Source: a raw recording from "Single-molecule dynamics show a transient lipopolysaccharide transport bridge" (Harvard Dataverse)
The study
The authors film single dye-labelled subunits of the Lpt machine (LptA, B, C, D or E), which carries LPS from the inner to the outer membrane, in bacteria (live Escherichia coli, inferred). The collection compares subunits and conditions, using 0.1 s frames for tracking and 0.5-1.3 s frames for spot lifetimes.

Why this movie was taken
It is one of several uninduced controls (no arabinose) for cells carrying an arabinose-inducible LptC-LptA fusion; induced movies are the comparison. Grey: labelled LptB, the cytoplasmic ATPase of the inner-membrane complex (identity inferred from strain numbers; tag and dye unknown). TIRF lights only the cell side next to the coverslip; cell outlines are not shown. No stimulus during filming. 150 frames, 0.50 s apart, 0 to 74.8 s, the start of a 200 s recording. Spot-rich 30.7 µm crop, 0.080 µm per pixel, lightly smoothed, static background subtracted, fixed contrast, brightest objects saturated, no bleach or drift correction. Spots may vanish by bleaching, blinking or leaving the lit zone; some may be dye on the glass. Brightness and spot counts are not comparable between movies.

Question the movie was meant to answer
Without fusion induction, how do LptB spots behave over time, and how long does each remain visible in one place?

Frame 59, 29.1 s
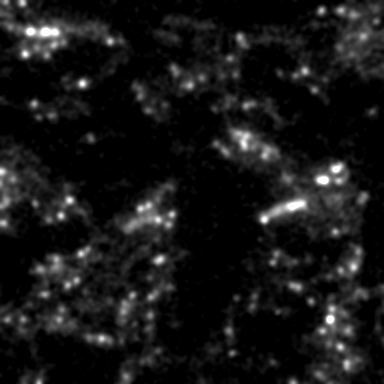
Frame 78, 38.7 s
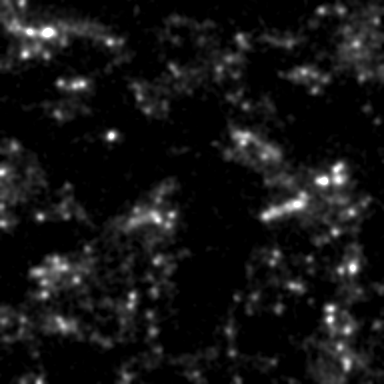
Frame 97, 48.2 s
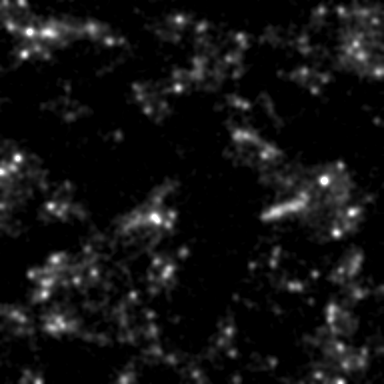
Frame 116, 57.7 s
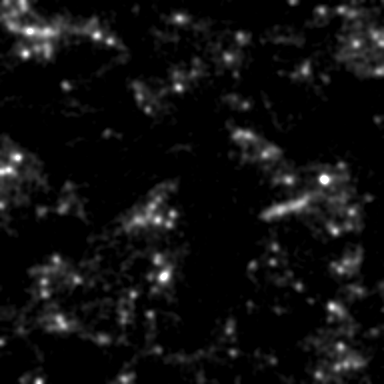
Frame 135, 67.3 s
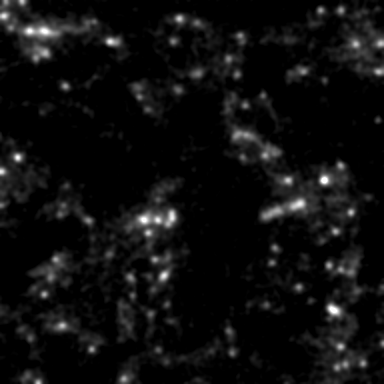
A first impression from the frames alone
A full arrive, halt and depart episode of LptB. Seen: a mobile spot comes along the arc at 39.7-40.2 s, halts from 40.7 to 49.2 s, then shifts along the arc until 52.7 s and is gone by 53.2 s; the neighbour stays. Near 51 s the moving signal lies close to the place that gains a long hold at 61.7 s. Inference: this is the best candidate for reversible capture of the inner-membrane complex, with a bound time of about 8.5 s not ended by bleaching. One event cannot exclude a second molecule passing just as the held dye bleached.

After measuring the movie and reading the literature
One LptB spot arrives, stops, then leaves
In one movie a single glowing spot of the motor for bacterial outer-membrane lipid transport drifts in, stays fixed for about nine seconds and moves off still glowing, which fits the short-lived attachments the study set out to measure but does not show what held it.

The Lpt machine carries lipopolysaccharide from the inner to the outer membrane. If its motor joins a bridge only briefly, a labelled LptB should drift, stop, then drift again. What held this molecule could not be tested: no bridge-deficient mutant, outer-membrane marker or faster recording of the event was available. The claim below is one event, chosen by hand.

The episode is seen. A mobile spot in an elongated patch stops beside a fixed neighbour and later moves off. Fits allowing for saturated pixels place the halt at frames 82-99 (40.7-49.2 s), with 25-32 nm scatter; an independent linker gives the same interval. One frame later the site is empty and a spot lies 0.36 µm away, moving until it is gone at frame 107. Mean squared step rises 30-fold. Brightness is 188 ± 5 in the halt and 172 ± 8 after, not distinguishable. The neighbour stays and drift is negligible. The excursion at 51 s passes 0.18 µm from the later long hold, so it is not the same site.

Could a second molecule have appeared as the first bleached? Locally this looks rare: a moving chain of three or more frames beside the site began in 0 of 113 other frames. Movie-wide, the evidence is less kind. Such chains follow 6 of 201 hold ends where 2.7 are expected by chance, and 16 of 469 over six movies where about 6 are expected. So about four in ten such events could be coincidence, and the excess of nearby spots vanishes beyond 6 pixels. I put one molecule for halt and departure at 78%, and for the arrival as well at 65%.

Repeats are weak. Two of five other movies hold a similar event, but in one the spot is much dimmer on leaving and in the other it shifts only 0.2-0.3 µm. Neither induced movie gave a convincing case, and the strict test found none in any of the five. No bleaching-free dwell time can be built from this.

Smoothing, enlargement and clipping could hide two overlapping molecules within the doublet, but could not create a stop followed by a jump.

An Lpt bridge is the natural reading, by inference. The nearest paper opened shows that linking an inner-membrane protein to outer-membrane proteins restricts its motion, in the colicin-Tol system. The source's own title announces a transient bridge, and these movies were made for spot lifetimes; its text could not be opened. What remains is an illustration of that conclusion, not a new finding.

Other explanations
1. Swap: the held dye bleached as a second molecule appeared, about 18%. For: population rate above, selection of the best case, shared patch. Against: 0 of 113 local chains, equal brightness, no overlap frame.
2. Real hold, but not a bridge (obstacle, crowded domain, cell edge), about 35%. For: the departing spot stayed slow and within 0.7 µm. Not tested.
3. Dye on the glass, under 3%: it moves before and after.
4. Drift, focus or cell movement, under 2%: neighbours stay put.
5. Blinking of a fixed spot plus unrelated traffic, about 3%: no fixed track at this site before f82 or after f99.
6. Processing. The movie is a spot-rich crop, enlarged 2x, spatially smoothed, background-subtracted, contrast-clipped and cut at 75 of 200 s. Smoothing merges spots closer than about 0.3 µm and clipping hides brightness steps in the doublet, so two overlapping molecules are not fully excluded. It cannot produce a stop and a 0.36 µm jump. The lag-1 time correlation in dim pixels is 0.37, from slow real signal or mixing of frames, not separated; the site empties within one frame, which argues against strong mixing.

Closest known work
PMC10842706 (source; tried, not opened): by title, same machine and same claim of a transient bridge.
PMC5852019 (nearest paper actually opened, passages): single-molecule TIRF of GFP-TolA; linking an inner-membrane protein to outer-membrane proteins strongly restricts its motion. Same principle and method; different system (colicin), and no spontaneous release in the passages read. Left over here: one LptB hold with both ends visible, which illustrates the source's claim rather than adding to it.
PMC8727689 (passages): Lpt complex stability depends on LPS, bulk protein levels; no single-molecule kinetics.
PMC12738788 (passages), PMC10794137, PMC13692018: Lpt papers; nothing on single-molecule bridge lifetimes with the words searched.
PMC13742822 (short text only): no match.

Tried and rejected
Population test, first control taken during the hold: large excess, rejected because the held spot masks near neighbours. With the emptied site as control, main end excess 0.082 [0.037, 0.129] for 3-9 px, 0.040 [0.002, 0.082] for 4-9 px, -0.003 for 6-9 px; much may be track fragmentation.
Two-ended cases, loose test, 3-9 px: main 5/110 (1.8 expected), other uninduced 3/69 (1.0), induced 1/81 (0.1); most unconvincing by eye (a check gallery).
Three-frame chain after hold end (observed/n, expected): main 6/201 (2.7), other2 1/54 (0.3), other3 3/54 (1.2), other4 1/49 (0.8), other5 0/30 (0), other6 5/81 (0.95). The focal event is found, so the test works.
Main f42-57: short shift, possible overlap, ambiguous. other6 f64-75: dim and flickering, rejected.
other2 refit: about 190-310 in the hold, 137 just before, 153 then 65 on leaving, so single-molecule identity is not supported by brightness. other4 refit: 140-216 in the hold, 180 and 140 on leaving, displaced 0.2-0.3 µm; brighter (200-270) in f100-102.
other5 has a large excess at hold starts (16/36 against 1.6), not explained.
Hold medians of 8-11 s in all six movies use an 8-frame minimum and no bleaching correction, so they are not bound times. They show no contrast between induced and uninduced that could test the bridge.
Not possible: 0.1 s recordings and non-bridging mutants were not among the movies listed.

